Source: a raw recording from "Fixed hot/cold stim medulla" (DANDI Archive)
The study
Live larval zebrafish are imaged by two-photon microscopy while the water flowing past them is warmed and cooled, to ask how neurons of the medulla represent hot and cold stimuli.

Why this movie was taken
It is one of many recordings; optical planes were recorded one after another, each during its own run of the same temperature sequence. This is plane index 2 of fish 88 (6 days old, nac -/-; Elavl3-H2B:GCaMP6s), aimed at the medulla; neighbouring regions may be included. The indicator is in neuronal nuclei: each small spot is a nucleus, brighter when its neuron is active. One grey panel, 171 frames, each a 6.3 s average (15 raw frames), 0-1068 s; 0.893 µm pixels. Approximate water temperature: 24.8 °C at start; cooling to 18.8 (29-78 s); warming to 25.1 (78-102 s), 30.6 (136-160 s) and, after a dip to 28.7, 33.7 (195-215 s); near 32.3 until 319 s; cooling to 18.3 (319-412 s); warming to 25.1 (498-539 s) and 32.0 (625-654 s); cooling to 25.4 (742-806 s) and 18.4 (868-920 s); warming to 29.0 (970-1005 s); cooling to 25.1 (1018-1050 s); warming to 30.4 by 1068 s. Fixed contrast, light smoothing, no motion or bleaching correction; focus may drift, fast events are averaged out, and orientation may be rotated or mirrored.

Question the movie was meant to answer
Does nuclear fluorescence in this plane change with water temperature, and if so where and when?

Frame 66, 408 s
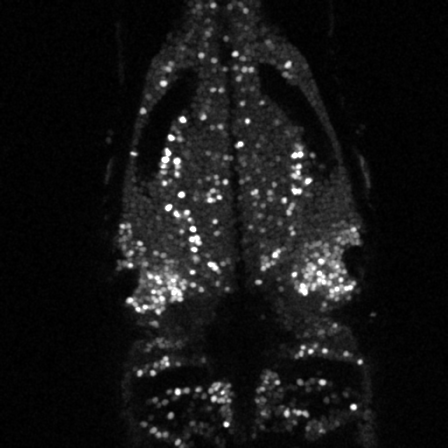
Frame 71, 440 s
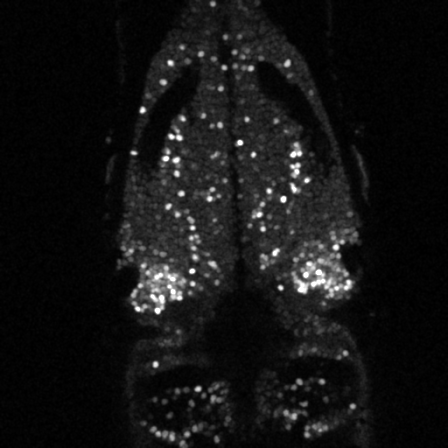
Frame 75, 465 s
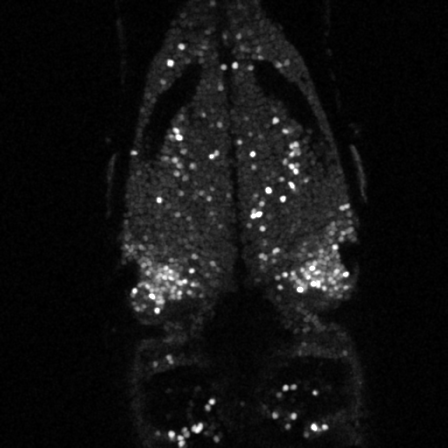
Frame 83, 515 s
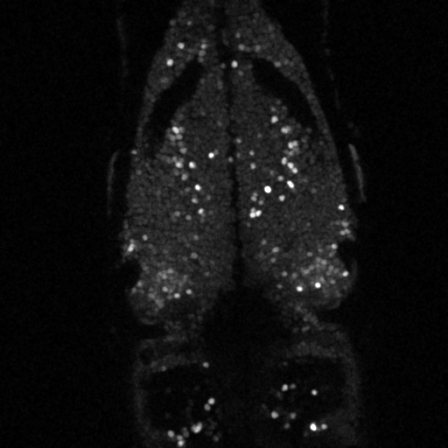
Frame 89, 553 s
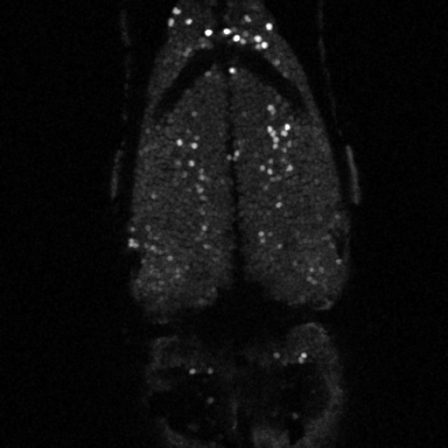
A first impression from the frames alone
Cold-active neurons switch off early in rewarming, while the water is still colder than when they were recruited. The patches stay bright through 84 s of steady cold (412-496 s), then dim together by 509-515 s, when a linear ramp puts the water near only 20-21 °C. The same happens at 88-94 s and 974-986 s. In the two long coolings that began in hot water, the patches were already brightening near 26-28 °C. Nuclear calcium decays slowly, so firing probably stopped even sooner than fluorescence shows. Simple loss of cold drive should leave substantial activity at 20-21 °C. Active inhibition by a warming signal, or cold afferents that fall silent when temperature rises, would fit better. Brain outlines barely move at 496-515 s, which makes refocusing a weaker explanation here than elsewhere.

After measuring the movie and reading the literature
Cold-activated brain cells quieten early during rewarming
In one young zebrafish, most brain cells in two patches that light up as water cools go dark again soon after warming begins, while the water is still colder than when they lit up, which fits cells that compare the water with its recent temperature.

Two patches of neurons at the sides of this dorsal hindbrain plane brighten as the water cools and darken soon after it begins to warm. The first reader saw this correctly, though a little early. Of 61 patch nuclei chosen without using any rewarming frame, 32 had lost half of their signal by 512 s, with the water near 20.6 °C, and 53 by 518 s, near 21.6 °C. In 53 of 61 the half level was crossed at a lower temperature on rewarming, median 20.4 °C, than in the cooling from 32 °C, median 24.7 °C.

The plane shifts with temperature in this movie, so focus is the first suspicion. Depth judged from anatomy outside the patches hardly changes during the drop, and depth-matched frames still differ between cooling and warming. Slow indicator, or a fish slower to change than the thermometer, would push the effect the other way (inference). A thermometer slower than the fish needs implausible delays in most movies.

The reader argued that loss of cold drive should leave substantial activity at 20-21 °C, and so preferred inhibition or afferents that fall silent. That assumes a drive set by absolute temperature. Yet the signal sags to 0.64 of its peak during the constant 18 °C hold, and 45 of 56 nuclei were recruited at a higher temperature when cooling began from hotter water. Cells that compare the water with a reference trailing by tens of seconds behave this way, and two or three degrees of warming would then remove most of their drive. Such a model, fitted to the first 620 s, predicts the later patch signal with R2 0.96, and added warming inhibition is fitted as zero in 5 of 7 traces.

One test went against this account. Fitted without the rewarming periods, it leaves the patches too bright in 3 of 3 rewarmings, by about 0.1, and 14 of 18 windows across the six movies err the same way. Faster indicator decay in warm tissue closes part of that gap, but little of it in the second rewarming. Some extra suppression, in the skin or in the brain, therefore remains possible. Blocking inhibition or warming very slowly would be needed to decide, and neither can be done here.

Cold-active cells in all five other movies, four fish in total, switch in the same order, but those are other planes and their focus was not controlled. In mammals the behaviour is known: cold endings fall silent on heating, explained by channel desensitisation, and mouse spinal neurons lose their cold response almost completely even within their cold range. What is left as new is the example in larval fish hindbrain.

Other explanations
1. Active central inhibition by warming, on top of adaptation: about 15-20%. For: the held-out shortfall above. Against: fitted gate 0 in 5 of 7 traces; 0.27 with little gain when the whole patch trace was used (cost 0.298 to 0.287). The needed tests, inhibitory blockers and very slow or small warming steps, cannot be run here.
2. Cold afferents silenced by warming: a peripheral form of the main explanation, known in mammals. Not separable here. It, or a more rapid form of adaptation, could also fill the shortfall.
3. Faster indicator decay in warm tissue: a contributor. Letting decay speed up threefold per 10 °C cut the shortfall from 0.13 to 0.05 in the first rewarming and from 0.10 to 0.05 in the third, but only from 0.10 to 0.08 in the second. True kinetics are not known.
4. Sensor lag: under 10% as the whole cause. For: logged temperatures are approximate, and a lag improves the fixed-threshold fit. Against: it runs to the -30 s limit in 5 of 7 traces, fits worse than adaptation in the training data of all seven, and cannot cause decline in constant cold.
5. Focus drift: about 5% for the patches, as the depth index is nearly flat in the key windows and the difference survives depth matching; not excluded as a modifier of amplitude, and not tested in the other movies.

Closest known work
PMC8374708 (opened in passages), the nearest: calcium imaging of mouse spinal lamina I projection neurons. Same: cold-responsive neurons adapt to held cold, and responses return almost fully to baseline even if a ramp starts or finishes well within their range. Differs: mouse spinal cord, fast skin ramps, response set by end temperature.
PMC4591370 (opened in passages): cold-sensitive endings fire on cooling and fall silent on heating; TRPM8 desensitisation in a model reproduces this hysteresis without inhibition. Differs: mouse peripheral endings.
PMC7272120 (opened in passages): warming suppresses ongoing cool-driven firing of mouse C-fibres. Differs: peripheral.
PMC13171105 (opened for three words): cold-selective lamina I neurons; no rewarming result in those passages.
Left as new: the same behaviour in cells of the larval zebrafish hindbrain region, for which no open report was found.

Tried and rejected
The whole-frame depth index was contaminated by cold activity in the other movies. Fixed threshold, with and without lag or warming gate, was worse than adaptation in training fits of all seven traces; on the test epoch the gated or lagged fixed-threshold fit was slightly better than adaptation for other3 (0.775 and 0.765 v 0.732). The first nucleus set was selected on dimness after rewarming and was replaced by an independent set. Could the excerpting have made it? Averaging to 6.3 s frames blurs timing by about one frame (roughly 1 °C) and a single plane can lose cells by focus shift; neither gives a 4 °C median difference at nearly constant depth (inference). Firing was not deconvolved.

